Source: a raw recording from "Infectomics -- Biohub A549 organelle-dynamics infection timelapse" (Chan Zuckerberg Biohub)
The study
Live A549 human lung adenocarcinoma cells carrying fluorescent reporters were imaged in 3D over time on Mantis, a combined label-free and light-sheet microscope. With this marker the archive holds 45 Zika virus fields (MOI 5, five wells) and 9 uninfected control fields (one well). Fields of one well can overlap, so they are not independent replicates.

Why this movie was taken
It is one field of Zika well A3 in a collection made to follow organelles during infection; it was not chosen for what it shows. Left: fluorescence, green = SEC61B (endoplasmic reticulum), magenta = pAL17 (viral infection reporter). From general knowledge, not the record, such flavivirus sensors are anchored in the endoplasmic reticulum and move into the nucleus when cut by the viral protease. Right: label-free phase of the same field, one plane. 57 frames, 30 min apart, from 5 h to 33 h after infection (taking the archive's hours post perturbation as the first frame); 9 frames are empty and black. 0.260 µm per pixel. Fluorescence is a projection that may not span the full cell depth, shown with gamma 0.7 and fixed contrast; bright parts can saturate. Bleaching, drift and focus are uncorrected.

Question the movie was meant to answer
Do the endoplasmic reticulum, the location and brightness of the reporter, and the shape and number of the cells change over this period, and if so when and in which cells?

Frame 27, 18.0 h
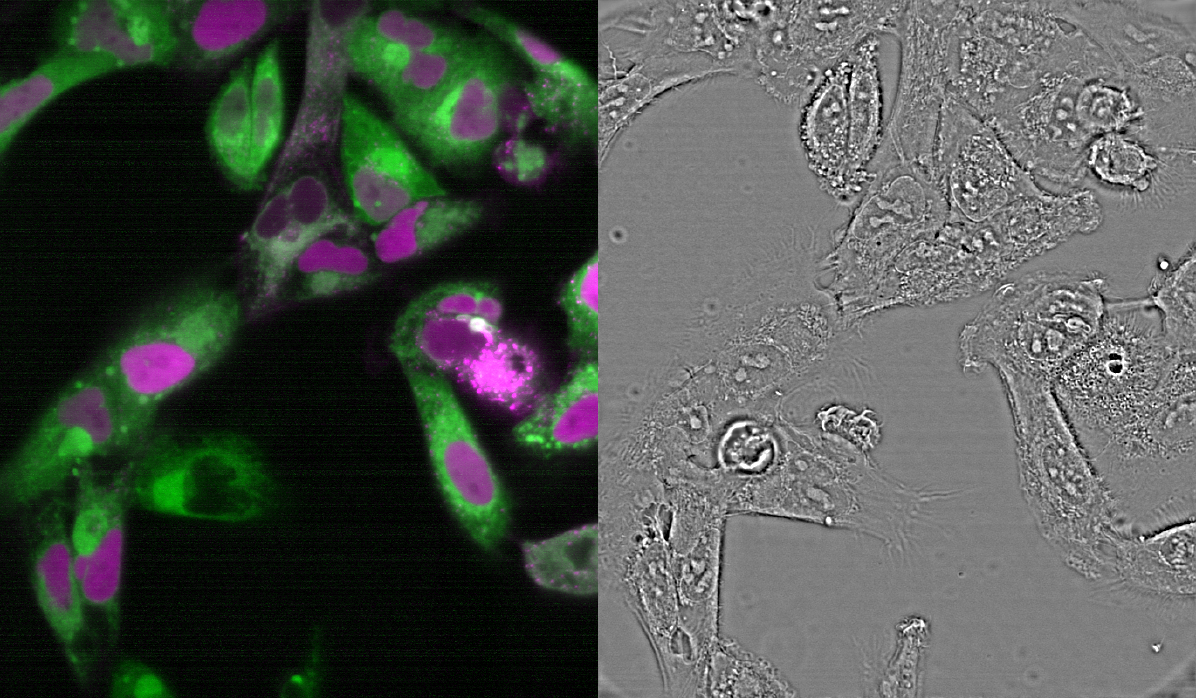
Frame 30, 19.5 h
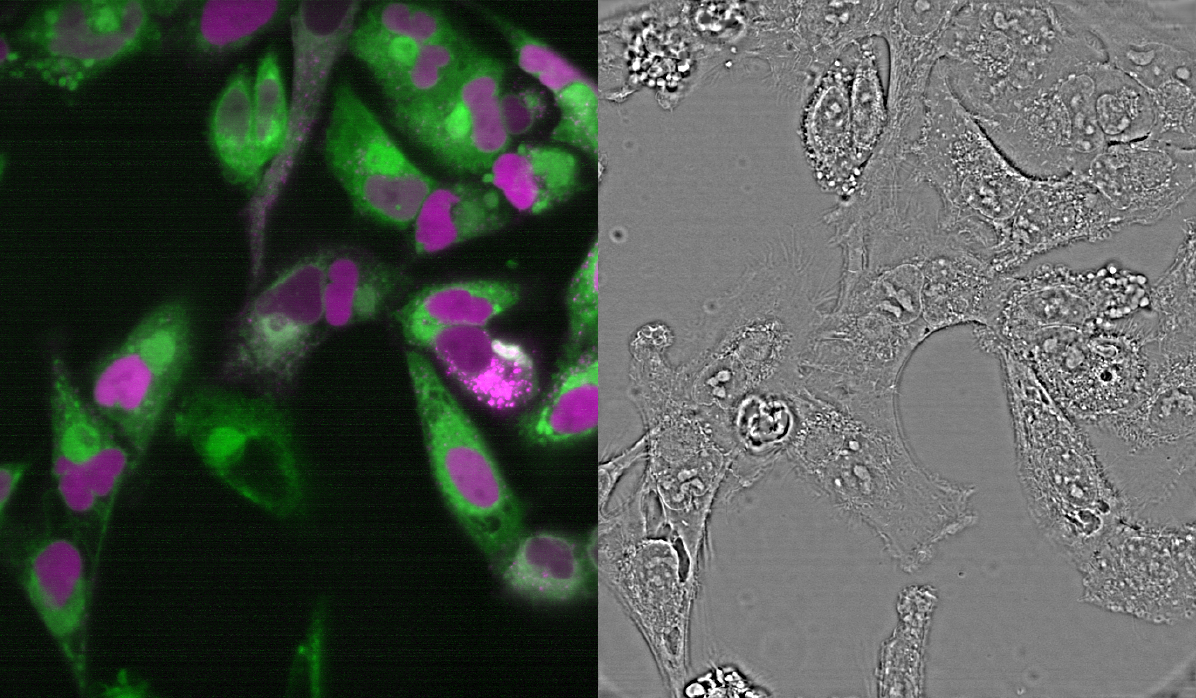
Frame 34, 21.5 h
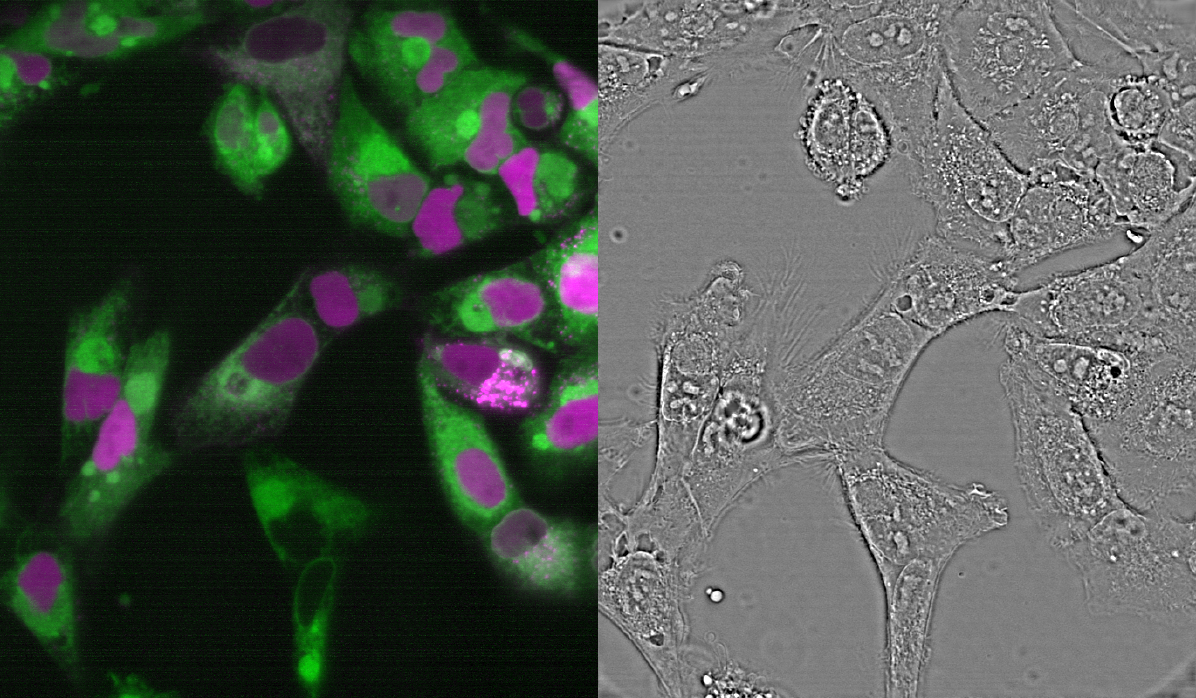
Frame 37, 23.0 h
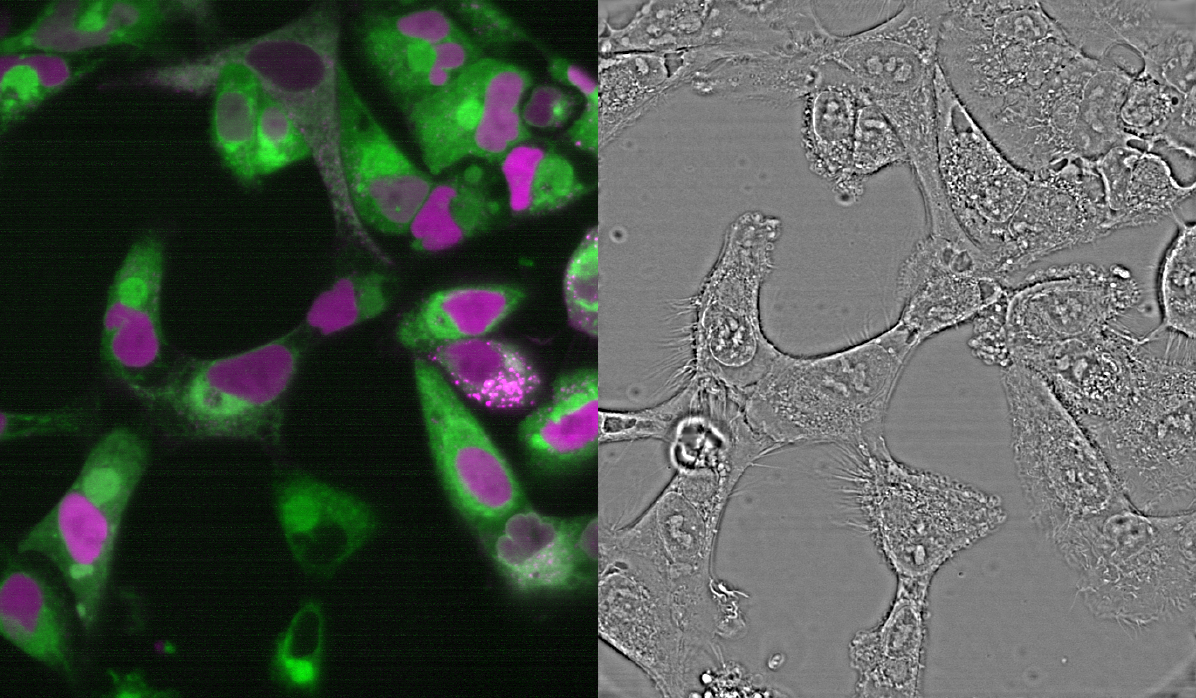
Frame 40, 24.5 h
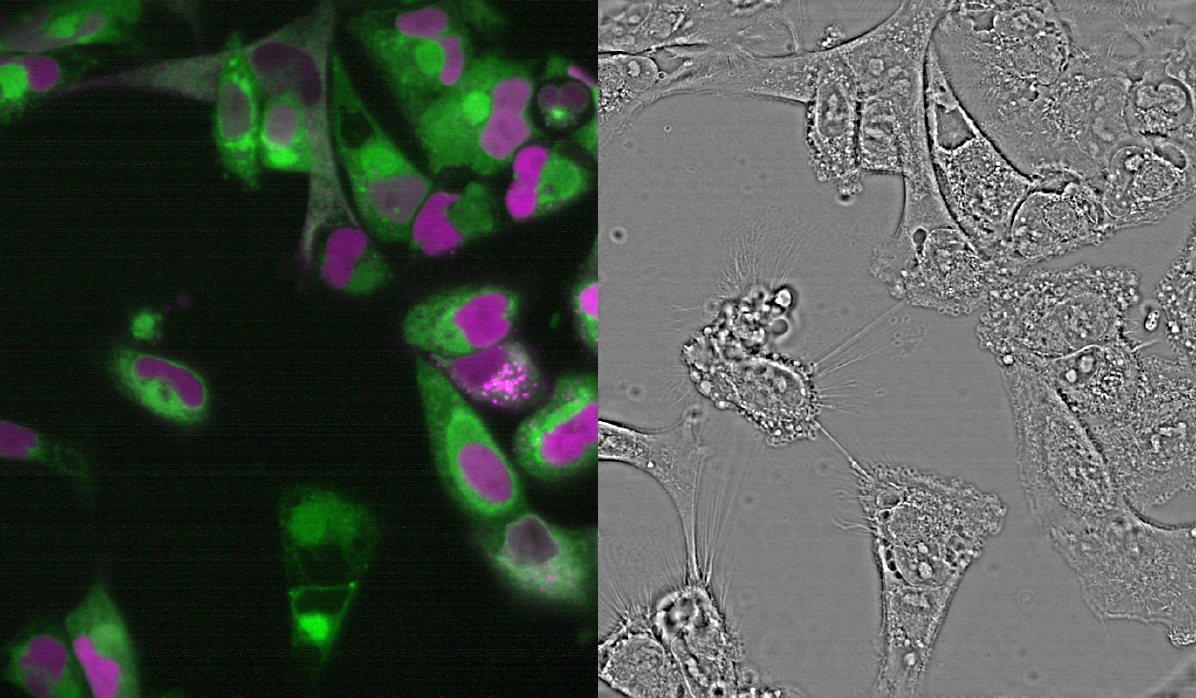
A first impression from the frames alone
The daughter that inherits almost no ER mass stays a rounded sphere for about 11 h and then blebs, while its sister spreads. Seen: the SEC61B mass passes through mitosis intact and goes mainly to one daughter, which refills its nucleus with pAL17 and spreads. The other daughter has a dim nucleus and little SEC61B. It is a sphere from about 19 h, gathers its scarce SEC61B into one bright focus at 23-26.5 h while its nucleus becomes lobed or divided around it, and is blebbed by 30.5 h. The notes follow the unequal split but not this long fate. Inference: a condensed ER that does not disperse at mitosis may act as one indivisible cargo, leaving a daughter with too little ER to make the membrane and adhesion proteins needed for spreading. Alternatives are a chromosome segregation error, mitotic damage or poor attachment unrelated to ER. One cell only.

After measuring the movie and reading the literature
ER-poor daughter spreads, then rounds and dies
In four of four selected divisions of Zika-infected cells with their endoplasmic reticulum packed into a compact ball, one daughter took the ball; the ball-less daughter in this movie spread first, rounded about two hours later and died an hour before its sister, while three others spread without rounding up promptly, so a shortage of endoplasmic reticulum is not shown to cause the rounding.

First, what is missing: control divisions were not measured, there are no 3D totals, and 'compact' was judged by eye.

In this Zika-infected field a cell whose endoplasmic reticulum (ER) had gathered into one ball divided at 17-18 h. The ball did not disperse: it passed to the lower daughter, and the upper one received fragments. At 18.5 h, with a bridge still joining them, the upper cell held about 11% of the pair's SEC61B, and 13-16% over the next 1.5 h. It was also only a third of its sister's area, so part of the shortfall is size.

The first reader's account of its fate needs correcting. The small daughter did spread: from 18.5 to 20 h it was flat, growing from about 148 to 207 µm2. It rounded at 20.5-21 h, as cells around it began to draw apart. Its ER gathered into a focus and its nucleus became lobed; phase later shows a flatter outline at several times. It was blebbed at 30.5 h. The ball-rich sister was blebbed at 31.5 h.

Does a poor ER share prevent spreading? In well A4 three more cells with a compact ball divided, and each ball went to one daughter. All three ball-poor daughters spread. One (share about 20%) kept a reticular ER and made a small new focus; it is last clear at about 27 h, with fragments near its place at 28 h, so it probably died before its sister. The others (about 37% and 30%) were followed alive to about 30.5 and 27.5 h. In B2 and B3 three looser masses were divided between daughters; in one B2 case most went one way. Measured shares of loose and compact cases overlap. Lobed nuclei occur in ER-rich cells too. Sampled frames of one uninfected field show no balls.

So the rounding is most probably infection-related retraction in an unusually small daughter (inference; cause untested). A threshold below 20% of the ER, or an effect on later survival, cannot be excluded. What is kept is narrower: a compact ER mass passed to one daughter in 4 of 4 selected divisions from two wells, or 4 of 5 if the dense B2 case is counted. Projection makes the shares approximate but would not easily create a ball seen entering one cell. Such masses resemble the main replication compartments of PMC10754076, whose text gave no match for mitosis or daughter; five searches found no report of this inheritance. All divisions in the remaining fields, scored blind in 3D, would test it.

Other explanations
ER deficit prevents spreading: about 7%. For: lowest share, worst shape. Against: it spread for about 2 h; its share rose, not fell, as it rounded; 3 of 3 A4 ball-poor daughters spread. Their shares (20-37%) are all above this cell's 11-16%, so a threshold below 20% is untested.
ER or ball deficit shortens later survival: about 15%, untested. For: the two poorest daughters (main, A4 first division) died, or probably died, before their sisters. Against: in the main pair by only 1 h; the other two were followed alive for about 6 and 8 h, too short to compare.
Unequal cell size or chromosome missegregation: about 20% as main cause. For: one third of the sister's area, small dim nucleus, later lobed. Against: lobed nuclei are common without this fate; no DNA channel.
Crowding or extrusion: about 25%, overlapping the best explanation; it sits among overlapping cells.
Wrong cell: below 3%; tracked every 30 min, bridge seen.
Projection: a rounded cell may lie partly outside the projected slab and overlapping neighbours add signal, so shares after 20.5 h are insecure and all shares approximate. Projection could hide a thin ER in the poor daughter, but could not easily make a ball seen entering one daughter over successive frames.

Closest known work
PMC10754076 (opened by keyword search only; abstract seen): flaviviruses gather ER into perinuclear main replication compartments, by live imaging. Same: a perinuclear ER mass in infected cells. Differs: 'mitosis', 'mitotic', 'daughter' and 'cell division' returned no match. Left as new: only the passage of such a mass to one daughter.
PMC9640912 (opened by keyword): live ER and protease reporter in dengue-infected cells; perinuclear ER brightening. Passages returned do not concern cell division.
PMC13337110 (not opened, abstract): symmetric ER inheritance in uninfected mitosis. PMC4554919 and PMC10320142 (not opened, abstracts): programmed asymmetric ER partition in Drosophila. PMC8435300 (not opened, abstract): deranged ER factories in Zika-infected glioblastoma cells.

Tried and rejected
Early-sphere reading: tested in phase, rejected (flat 18.5-20 h). ER deficit as cause of non-spreading: tested on three A4 divisions, came out against.
Measurements against my own reading: ball-poor shares were 20-23% (17-17.5 h), 37% (25 h) and 30% (19.5 h) in A4, against 46% (B2) and 34% (B3) for looser masses. These overlap, so share does not separate compact from loose masses; undivided passage is a visual judgement. A further B2 division at about 12.5-13.5 h had a fairly dense mass that went mostly, not wholly, to the upper daughter, the lower keeping a clear part (not measured); if it is counted as compact, the count is 4 of 5. A B3 division at 13 h had no ball and both daughters spread. Earlier main-movie divisions (10.5, 12, 13 h) were not scored. Polygon overlays of a check could not be displayed, so those outlines are unverified. Checks (late A4 fates, control divisions) gave no pictures.

